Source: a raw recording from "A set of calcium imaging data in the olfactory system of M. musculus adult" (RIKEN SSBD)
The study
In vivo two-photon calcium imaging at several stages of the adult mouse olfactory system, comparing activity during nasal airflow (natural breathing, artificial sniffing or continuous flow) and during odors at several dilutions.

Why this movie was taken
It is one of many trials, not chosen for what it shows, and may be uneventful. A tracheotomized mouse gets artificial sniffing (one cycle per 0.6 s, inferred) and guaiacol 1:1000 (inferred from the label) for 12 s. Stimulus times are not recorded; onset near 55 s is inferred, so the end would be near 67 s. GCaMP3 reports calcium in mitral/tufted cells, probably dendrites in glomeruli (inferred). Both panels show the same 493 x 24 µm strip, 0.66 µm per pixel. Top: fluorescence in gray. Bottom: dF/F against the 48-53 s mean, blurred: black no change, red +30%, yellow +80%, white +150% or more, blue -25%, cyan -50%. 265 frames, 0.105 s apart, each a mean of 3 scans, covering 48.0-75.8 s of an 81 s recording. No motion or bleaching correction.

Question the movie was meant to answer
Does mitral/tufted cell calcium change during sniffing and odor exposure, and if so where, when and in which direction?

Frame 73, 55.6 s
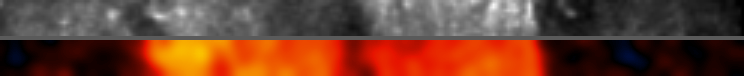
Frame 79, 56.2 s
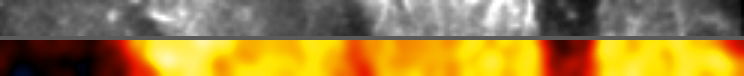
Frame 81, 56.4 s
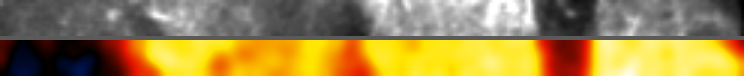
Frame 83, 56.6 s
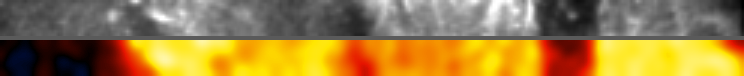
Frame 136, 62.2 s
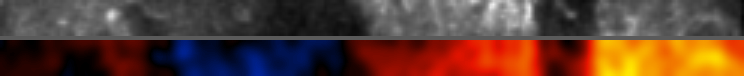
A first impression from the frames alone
An early, strong guaiacol responder falls silent to odor and air, stays silent for seconds after odor, then regains its sniff response. Seen: the neighbors rise with the first responders at 55.6 s, approach baseline by about 59-60 s while the two other responding glomeruli stay high, sit below baseline until about 72 s, and respond to air again by 75.0 s. Inference: the silence includes the air response and outlasts the odor, so loss of odor drive alone cannot explain it. Receptor neurons may enter depolarization block or deep adaptation, or their terminals may be inhibited by a slow GABA-B-type mechanism. Bright-glomerulus tufts keep their sniff rhythm throughout, so the effect is local. My notes record the same sequence in three other trials of this field, with earlier loss there, which hints at memory across trials.

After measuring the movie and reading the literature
Strong odor responder goes quiet to air afterward
In all four guaiacol trials from one field of a mouse olfactory bulb, a region that responded early and strongly soon flipped the timing of its sniff rhythm, sank below its starting brightness, and after the odor ended had almost no rhythm for about four seconds or longer while its neighbor kept following every sniff.

What was not tested comes first. No movie shows receptor terminals, another dose, another odor or another animal, so the cause is inferred. The source paper could not be read.

Mitral/tufted dendrites in this strip follow each artificial sniff before odor. Guaiacol excites three domains. The dim domain between the unresponsive left end and the bright glomerulus, region A, is among the first, marginally before the bright glomerulus and about 0.2 s before the right one. It falls through baseline at about 60 s with odor still on, and at 68-70 s lies 28-56% below it.

Its sniff rhythm changes in two steps. First it inverts: 36 of 36 late-odor cycles across four trials are out of phase with the bright glomerulus, against 0 of 24 before odor. The inversion is present by 57 s, when A is still bright, so it is not a leftover of a fading signal. Then, after odor, it nearly vanishes: A1 is at noise in four of four trials, while A3 keeps a trace, at most 6%, in two. The bright glomerulus keeps its rhythm. A regains its rhythm fully in one trial, partly in another, and has barely begun in the other two.

Artefacts do not explain this. Lateral shift is 0.3 um or less in all trials, A is not clipped at black, and the bright glomerulus in the same scan lines is spared. Frames sample each sniff 5.7 times. Fine contrast drops 9-16% in A during odor, so a small axial shift is excluded only indirectly. The left end's inverted rhythm does not leak into A, since it continues after odor while A is flat.

The best account, about 55%, is that A's receptor neurons are overdriven and stop firing. A review predicts silence of the most sensitive ones. Early inversion favors depolarization block; a further fall of A at offset in four of four trials speaks against it and for adaptation. Also against: the right glomerulus peaks higher in three trials and does not collapse. Bulbar inhibition or intrinsic adaptation, about 35%, is a serious rival, since output can adapt beyond input and after-odor suppression is published. Simple inhibition from odor-active neighbors fits poorly, because A falls when odor stops.

Memory across trials is only suggested. The nearest opened paper is the review. What remains as new is inversion, then near loss, of one region's airflow rhythm with its neighbor spared, seen in one field. Deciding needs terminal imaging across doses with air puffs during the silence.

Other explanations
(1) Inhibition or intrinsic adaptation within the bulb, about 35%. For: output adapts beyond input, and polarity changes occur in output but not input; inverted OFF activity lasts seconds in mouse bulb; sniff-locked inhibition would also invert the rhythm. Against: simple inhibition from odor-active neighbors should lift at offset, yet A falls in 4 of 4 trials, while L rises in 4 of 4 and B clearly in 3 of 4. Slow self-generated inhibition (e.g. GABA-B) is not excluded.
(2) Scattered or out-of-focus signal causes the inversion, about 10% for that part. L scatter is excluded: L's inverted rhythm continues after odor (0.0227 vs 0.0230) when A is flat; B scatter would be in phase; the inversion is large at 57 s within A.
(3) Motion, focus, bleaching, display, under 5%. Lateral shift 0.3 um or less and B spared in the same scan lines; A recovers in trial 21; axial shift only indirectly tested.
(4) Blood absorption, under 5% (inference): it could dim A but not abolish its rhythm alone.

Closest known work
Nearest: PMC8369031 (opened), a review: most sensitive receptor neurons respond transiently then go silent at high dose or on a strong background. Same logic; prediction only, and nothing on airflow rhythm in the passages read.
PMC13066794 (opened): after-odor suppression and inverted OFF patterns lasting seconds in mouse bulb. Here suppression starts during odor and includes the sniff rhythm; 'inverted' there means ensemble activity, not sniff phase.
PMC8474650 (opened): output adapts beyond input; 18 of 500 output measurements change polarity across repeated pulses.
PMC8059884 (opened): biphasic glutamate input in 26 of 748 pairs, more adaptation at high dose; 3-4 s odors.
PMC4585128 (opened): 30 s odor reduces later odor responses for minutes, attributed to peripheral adaptation; no air rhythm.
PMC7378796 and PMC13116878 (opened): sniff locking and airflow-driven baseline; the first has modest odor-evoked phase shifts in mitral cells, no loss in passages read.
PMC5890244 and PMC3610170 (opened): no match in passages read.
Lecoq 2009 (PMC6666444): not open; by title a possible input-side precedent.
Left as new: within-odor inversion followed by near loss of one region's airflow rhythm, with a neighbor spared.

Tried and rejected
Tests that could not be run: receptor-terminal imaging, GABA-B block, dose or odor series, axial focus control. 'Memory across trials' not established: recovery is later in 22 than 21, but 24 and 25 are censored; 25 is milder than 24 on two measures (A1 peak 157% vs 146%; late-odor A1 -25% vs -33%); trial 23 and intervals are missing; every available trial starts with a normal rhythm in A. Rejected: lateral motion, duplicates, saturation, floor clipping, bleaching, scatter from L or B. Chance rhythm: off-frequency null. Inversion is not unique to A: L is always inverted and C is weakly inverted after odor. Processing: each frame averages 3 scans, giving 5.7 frames per sniff cycle, so 1.67 Hz is not aliased; smoothing, gamma and the dF/F scale cannot invert one region and spare its neighbor; the excerpt (48.0-75.8 s) hides the end of recovery.

